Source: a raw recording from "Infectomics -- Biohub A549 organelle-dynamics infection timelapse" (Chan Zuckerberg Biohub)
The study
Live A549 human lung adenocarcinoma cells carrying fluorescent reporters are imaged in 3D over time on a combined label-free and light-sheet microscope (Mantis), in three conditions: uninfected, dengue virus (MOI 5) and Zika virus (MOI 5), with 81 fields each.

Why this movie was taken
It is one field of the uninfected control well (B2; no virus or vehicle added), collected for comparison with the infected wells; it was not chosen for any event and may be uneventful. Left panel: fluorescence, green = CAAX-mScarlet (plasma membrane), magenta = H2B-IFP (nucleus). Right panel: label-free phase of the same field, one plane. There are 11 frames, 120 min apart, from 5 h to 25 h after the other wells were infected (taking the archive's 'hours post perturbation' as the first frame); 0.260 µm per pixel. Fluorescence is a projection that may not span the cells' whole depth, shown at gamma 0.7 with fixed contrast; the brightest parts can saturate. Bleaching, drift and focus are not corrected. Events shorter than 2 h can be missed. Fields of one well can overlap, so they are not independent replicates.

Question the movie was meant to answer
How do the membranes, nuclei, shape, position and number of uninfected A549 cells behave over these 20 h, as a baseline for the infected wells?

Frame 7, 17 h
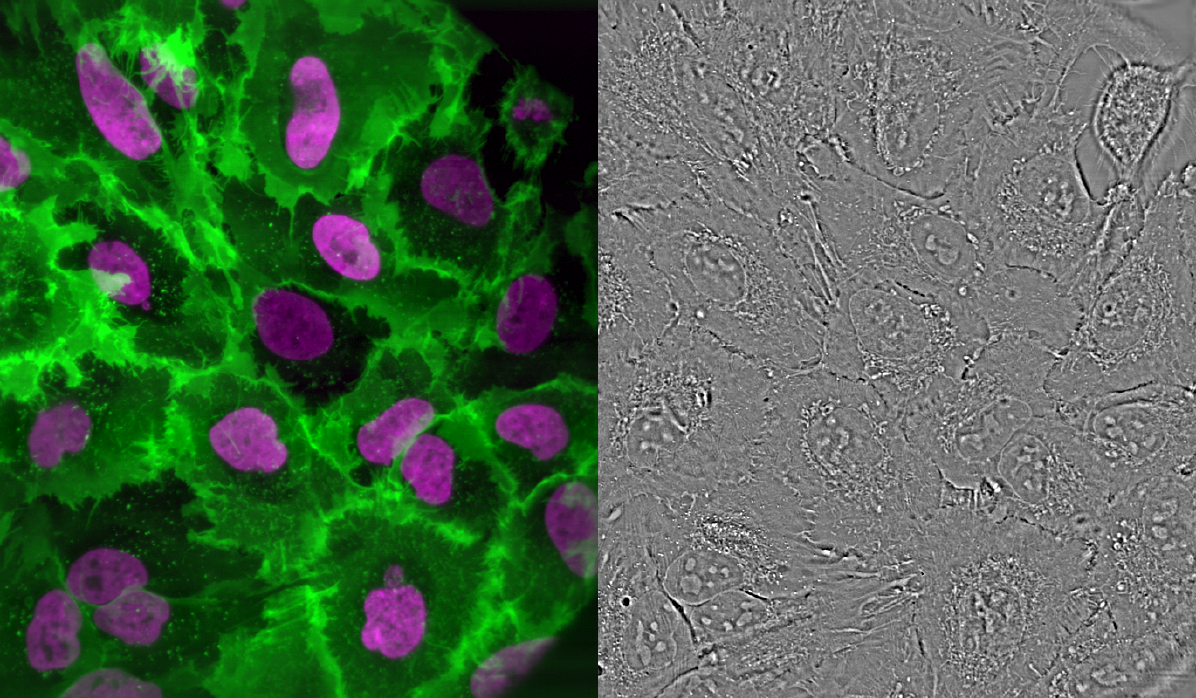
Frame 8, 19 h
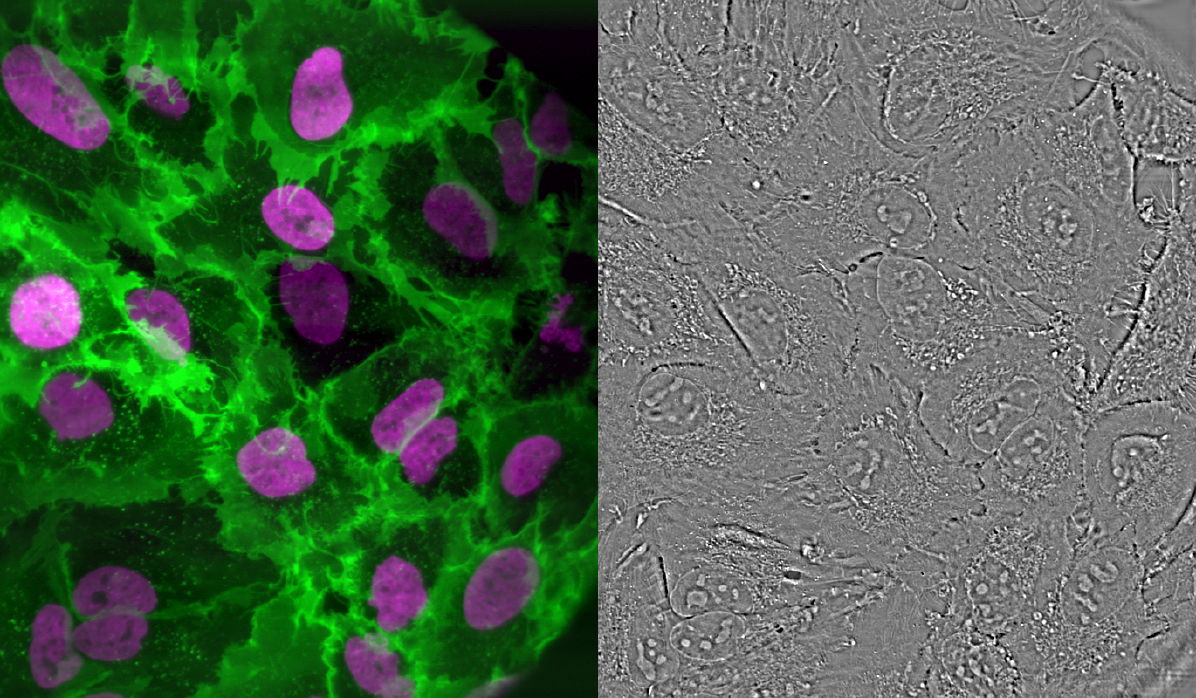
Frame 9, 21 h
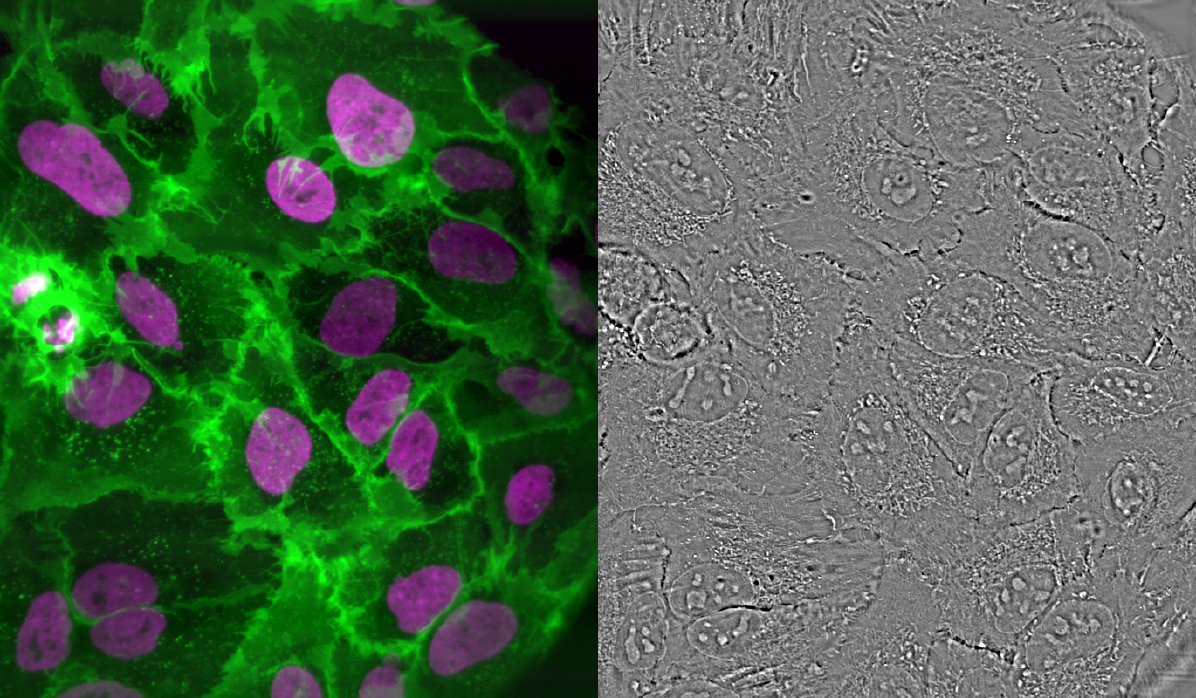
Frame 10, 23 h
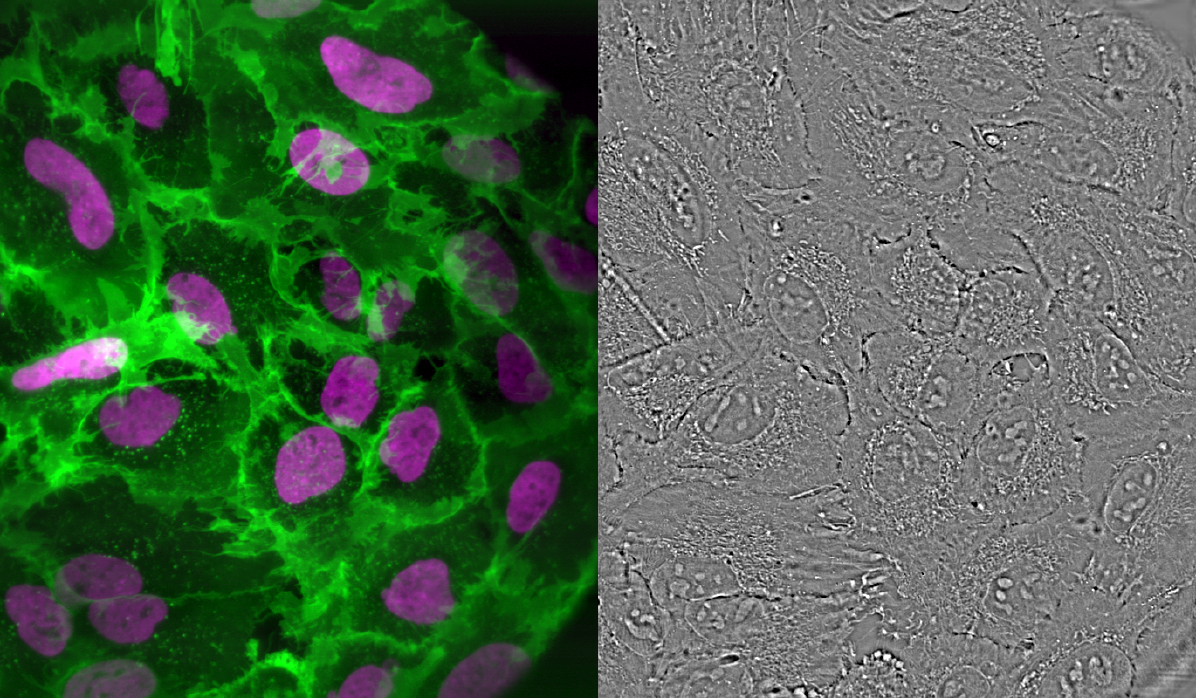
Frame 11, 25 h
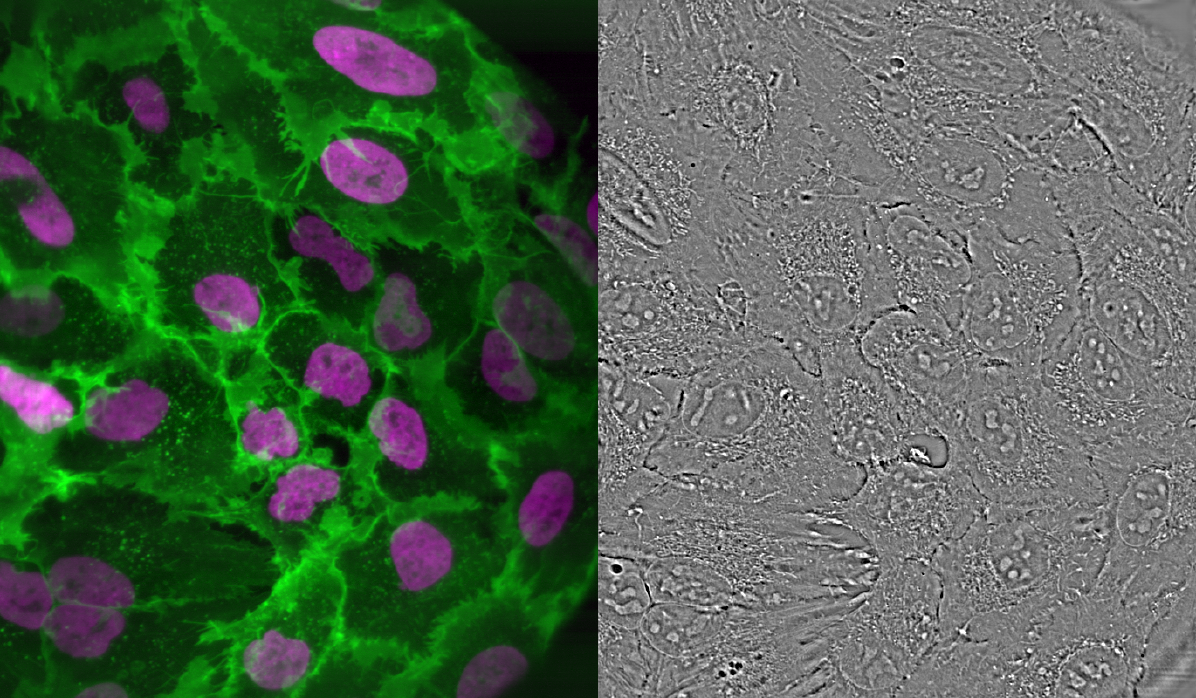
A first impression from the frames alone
Mitosis with unequal chromatin masses is followed by one long H2B-bright body instead of two nuclei. Frames: at 21 h, two compact chromatin masses lie under intense CAAX signal in two rounded phase profiles; one is a bar, the other a clumped ring with an H2B-poor centre. At 23 h there is one smooth, slightly stepped, elongated H2B body, and at 25 h still a single body, cut by the field edge. Established knowledge: a tilted anaphase set can look like a ring, while furrow regression leaves tetraploid or binucleate cells. Inference: furrow regression with nuclei pressed together, a chromatin bridge, or a departed sister could all fit. In the infected wells, such an outcome might be misread as virus-induced cytokinesis failure or fusion, so its spontaneous rate matters.

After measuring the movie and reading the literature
Dividing cell leaves one visible long nucleus
In one uninfected lung cancer cell at the edge of the picture, division is followed by one visible long nucleus that is about the size of a single daughter, so the other daughter has probably left the picture, although it was never seen and a failed division is not excluded.

The tests that would settle this, a z-stack and the field to the left, are not available. What follows is a size comparison for one cell.

A bright cell at the left edge of an uninfected field enters mitosis after 19 h. At 21 h its chromatin lies in two compact masses inside two rounded cell profiles, as in late anaphase or telophase. At 23 h one long bright nucleus is seen, and at 25 h one nucleus cut by the border. The masses differ in shape, but not clearly in amount: projected H2B differs by about 8%, with saturation.

Does that nucleus hold both chromosome sets? Summed H2B cannot say directly, because the projection loses signal in mitosis. Ordinary divisions give a ruler. In eight divisions with inspected outlines, single daughters had 0.46-0.86 of the mother's area and 0.34-0.71 of her H2B; pairs had at least 1.18 and 1.02. The body has 0.81 and 0.73. None of eight pairs is that small. Its H2B is just above the single-daughter range, and a ninth division, K, set aside as a probable wrong lineage, gave larger daughters. Elongation is not special: a daughter in 004000 is as long and thin.

Against a departed sister, only 2 of 9 divisions separated the 27 µm needed for exit (2 of 10 with K), and neighbours moved away from that border. Phase does not help: my septum search missed two of three real pairs. Stacked nuclei or one tetraploid nucleus remain possible. I put a sister lost at the field edge at about 70% and a failed division at about 20%. Cropping of the field could therefore have produced the finding, and projection could hide two stacked nuclei.

Field 003000 holds a better candidate for late binucleation. Two nuclei, probably sisters (their anaphase was not filmed), stay linked by a thin H2B thread while up to about 55 µm apart, with a CAAX peak between them until 17 h. That peak fades at 19 h and is gone at 21 h; at 23-25 h the nuclei touch, 17 µm between centres. Against this, the thread could not be followed across the whole gap at 13 h, and some of the border belongs to a neighbouring cell. This is one pair; its cause is untested. Bridge-driven late binucleation is already published in human mammary cells (PMC3343085) and spontaneous bridges in HeLa (PMC12577367).

No paper accompanies the record. Infected wells were not tested. The edge cell should not be scored as a cytokinesis failure in the baseline; cells whose sisters can cross the border should be left out of such counts.

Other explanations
1. Furrow regression with two nuclei pressed together or stacked in projection: about 15%. For: step and H2B dip (core 0.70-0.76 between 0.90 and 0.96 or more). Against: area and H2B below all 8 pairs; solidity 0.93 against 0.87-0.89 in the touching pair in 003000. Stacked nuclei would share area in a projection and are not excluded. The phase test cannot decide: an automated line search gave 0.88 for the body, 0.99-1.15 for singles and 2.17 for the 003000 pair at 23 h, but missed that pair at 25 h (1.16) and touching pair A (0.94), so it failed 2 of 3 positive cases.
2. One restituted tetraploid nucleus: about 7%. For: single outline; body at or above the top of the single-daughter range. Against: two separate rounded profiles at 21 h. No calibrator for such a nucleus exists here.
3. Chromatin bridge to an off-field sister: about 4%. No thread is visible leaving the body.
4. Another bright nucleus entered and both daughters left: about 4%. Not excluded by a 2 h gap; brightness and position argue against.
5. Splice or display fault: negligible; neighbours are continuous. Saturation hides internal H2B detail but does not create the body.

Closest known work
PMC3343085 (passages opened): nearest. H2B-GFP human mammary cells; unbroken chromatin bridges cause furrow regression and binucleation. In 22 h filming of bleomycin-treated cells, 3 of 14 divisions became binucleate this way, 4.6-12.0 h after anaphase. Same: the probable 003000 control event. Differs: cell type, and no treatment here. The edge cell shows no bridge.
PMC12577367 (passages opened): spontaneous bridges in HeLa, about 10% of bridged cells binucleate. Different cell line.
PMC5180086 (title and abstract opening only): Zika-associated mitotic abnormalities in neural progenitors; context for infected wells only.
Left as new: nothing about mechanism; at most one uncontrolled A549 example in 003000.

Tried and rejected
Integrated H2B as DNA content: rejected, since the projection does not conserve signal through mitosis; used only as a ratio against other divisions.
Phase septum search: failed 2 of 3 positive cases, so the lack of a septum is not counted as evidence.
H2B dip as a sign of two nuclei: not decisive; the true touching pair shows only a similarly weak dip.
Missing sister in another field: template matching found the known 003000/004000 overlap (0.998-0.999, consistent offset) but no consistent offset with the main field.
Tile-based drift: too scattered; individual neighbours used.
Connected components merged touching sisters; watershed outlines used.
Earlier statements withdrawn: that no phase septum counts against two nuclei, and 75% confidence.

